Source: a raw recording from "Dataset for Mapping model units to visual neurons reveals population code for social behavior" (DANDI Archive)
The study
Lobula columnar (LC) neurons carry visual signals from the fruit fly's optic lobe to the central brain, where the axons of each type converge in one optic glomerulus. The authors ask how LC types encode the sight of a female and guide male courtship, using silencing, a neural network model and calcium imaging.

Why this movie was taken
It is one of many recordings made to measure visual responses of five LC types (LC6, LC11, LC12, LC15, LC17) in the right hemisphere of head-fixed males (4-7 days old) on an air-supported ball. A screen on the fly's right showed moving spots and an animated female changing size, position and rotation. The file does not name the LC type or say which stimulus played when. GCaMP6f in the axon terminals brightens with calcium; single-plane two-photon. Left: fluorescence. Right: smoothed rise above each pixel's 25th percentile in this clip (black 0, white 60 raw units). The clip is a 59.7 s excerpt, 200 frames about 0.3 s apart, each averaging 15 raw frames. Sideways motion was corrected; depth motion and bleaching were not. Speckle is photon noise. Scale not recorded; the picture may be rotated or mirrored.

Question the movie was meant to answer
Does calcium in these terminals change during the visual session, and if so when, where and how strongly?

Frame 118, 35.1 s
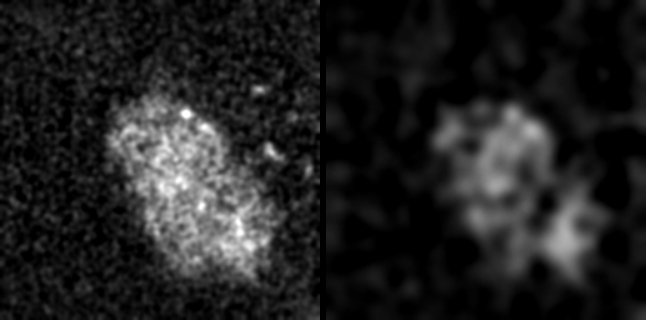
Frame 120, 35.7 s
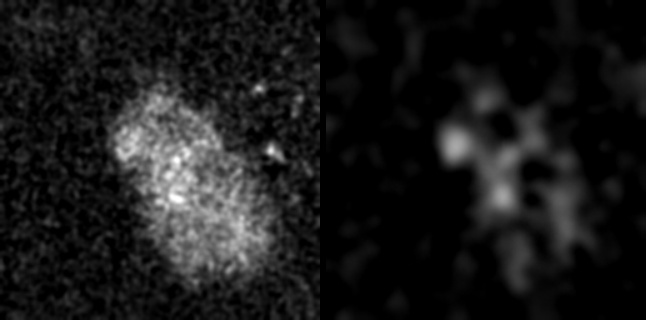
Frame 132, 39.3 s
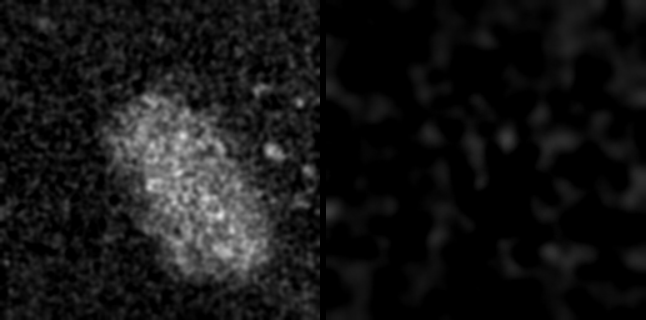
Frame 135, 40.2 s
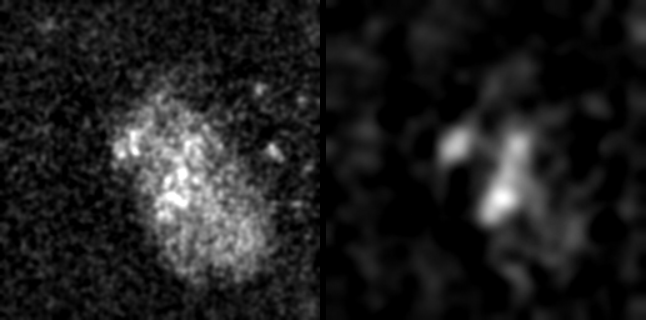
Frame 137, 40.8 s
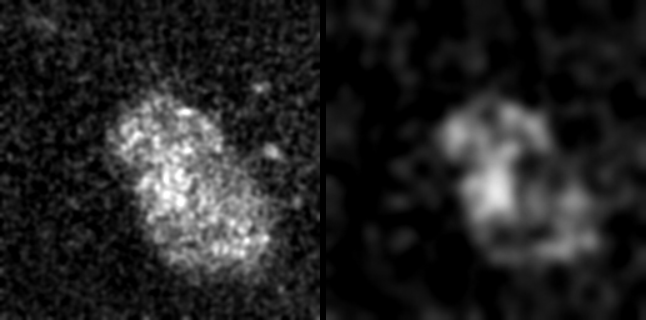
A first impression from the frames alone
Two sets of terminals take turns, and either can lead. Frames: at 35.1 s the rim point and opposite end are strong; by 35.7 s the flank patch and centre dominate. At 40.2 s the flank and central band rise almost alone, and by 40.8 s the rim and opposite end have joined. From 45.3 to 45.9 s the rim point fades while the flank strengthens. Knowledge: calcium does not pass between separate axons, so an exchange of sites implies different axons or separately controlled branches. Inference: the glomerulus may hold at least two functional subgroups of one LC type, through coarse retinal order or different inputs. This is notable because most optic glomeruli are thought to lose retinal position. The reversible order argues against a fixed conduction delay or a gradient in indicator kinetics.

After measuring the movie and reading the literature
Two terminal groups alternate in one fly's glomerulus
In one fly, two sets of nerve endings inside a single visual glomerulus peaked at different moments in 4 of 4 strong bursts of activity, on top of a much larger shared rise; the cause is untested, but the timing resembles a virtual female sweeping back and forth.

What cannot be tested comes first: the movie names neither stimulus nor cell type, has one plane and one channel, and no replicate fly is identified. Cause is therefore inferred.

What is seen: in 4 of 4 strong bursts in one fly, terminals at a flank patch and centre peak at different times from a rim point and the far end. This sits on a shared rise holding 76-87% of active variance; the exchange is 3-4%. It is more than noise: against 500 surrogates with one shared time course, no surrogate matched the agreement of maps across bursts, and one matched the burst 1-burst 4 agreement (r 0.90) found with maps from bursts 2 and 3. Single bursts are only marginal (8-26 of 500).

The claim that either group can lead fails. The rim group is ahead first in 4 of 4 bursts by raw contrast, 3 of 4 with held-out maps; burst 2 is unclear. It comes back after the flank in 3 of 4 on held-out maps. A fixed delay cannot give rim-flank-rim.

A plausible reading is a stimulus reversing direction. Burst 4 repeats burst 1 after about 10 s, and the paper's 'vary female' sequences last 10 s with passes of 5, 3.33 and 1.67 s. One fitted start time places four turnarounds on the four flank bursts, and the documented durations beat 400 of 400 random sets jointly, still 171 of 171 with the later frames included. Against it, only 4 of 7 predicted turnarounds have a flank response, bursts 2 and 3 recur poorly, and single-group fits are not decisive. Adaptation or behavioural state could explain the fading but was not tested. Position, size, response dynamics and another 10-s female sequence all remain open.

Averaging over 0.3 s can blur the order but not create it; static puncta argue against motion without excluding depth shifts.

The nearest opened paper finds weak retinotopy and small-field boutons in the LC6 glomerulus; anatomy found no axon topography in 12 of 20 types. The source paper sums over the glomerulus. None of 5 other movies shows a stable two-group exchange, one shows a shifting pattern.

Verdict: a real, small, ordered difference between terminals in 1 fly; reversible lead rejected; retinal order possible, unproven. Aligning the full recordings with the stimulus log would decide.

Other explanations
1. Female size rather than position (20%): same pass structure. Needs rim terminals suppressed at largest size. Not testable without labels. Rotation is less likely, as -180 and +180 degrees are the same image yet only one phase of the sweep responds.
2. Different dynamics, rim transient/ON-OFF and flank sustained, not different tuning (20%). For: rim peaks bracket the flank peak in 3 of 4 bursts on held-out maps. Not excluded.
3. Another 10-s female sequence, optimised or natural (15%). Explains the 10-s recurrence; keeps subgroups, removes the sweep reading.
4. Depth motion locked to stimulus or walking (7%). Against: puncta and sideways position steady. Not excluded in one plane, one channel.
5. Off-target neurites, especially at the rim point (10%). Genotype not recorded. The opposite end sharing the pattern (residual r 0.57) argues mildly against.
6. Fixed delay or indicator kinetics (3%). Against: rim before and after flank in the slow bursts.
7. Moving-spot trials 2.4 s apart (5%). Intervals partly fit, but spots move one way and are shown once per round.
8. Noise or a shared signal alone (3%): a check. Rivals overlap, so the figures do not sum to 1.

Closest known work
Nearest: PMC7744102 (opened, passages): LC6 axons keep weak retinotopy (index about 0.2, EM), and putative single LC6 boutons in the glomerulus had receptive fields of no more than about 20 degrees. Same: terminals with separate local tuning in one glomerulus. Left as new: only the ordered exchange between two coarse groups during bursts, in 1 fly, type unknown.
PMC9849133 (opened, passages): rough axon topography in LC4, LC9, LC22, LPLC1, LPLC4, LC16, with LC6 and LC10 known; none in 12 of 20 types. That LC11, LC12, LC15, LC17 are among the 12 is my inference from the lists.
PMC5293491 (opened, passages): terminals overlap in most types; looming excites several axons spanning LC6/LC16 glomeruli, then integrated.
PMC9651947 (opened, no passage matched; abstract only): behavioural modulation of LC types.
PMC11071487 (not opened): VPN synapses not retinotopic within clusters on descending neurons.

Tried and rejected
Rejected: 'either can lead' (rim first in 4 of 4 raw, 3 of 4 held-out); strict turn-taking (3-4% of variance); pure gain change (frames 118 and 121 have opposite contrast at similar total); fixed lag (cross-correlation peaks at zero).
Went against my reading: 3 of 7 predicted turnarounds without flank response, bursts 2-3 recurring poorly, per-group fits not decisive, per-burst surrogate p of 0.016-0.052, first surrogate design significant only on average. The early burst at 2.1 s (frames 7-9) shows only a rim bias (-3.8 SD), no exchange, and its second map does not match the others (cosine 0.05-0.27). The small events at 28.8, 50 and 57 s show no exchange either.
Could processing have made it? Averaging 15 raw frames (0.3 s) can blur or hide order, especially in the fast burst 3, but each raw frame is 20 ms, so it cannot create shifts over 0.6-1.5 s. A fixed 25th-percentile baseline affects only the right panel; I used the left. Rigid shift correction was small. Single-plane imaging could hide depth motion. The excerpt cuts off the third repeat and the rest of the session.

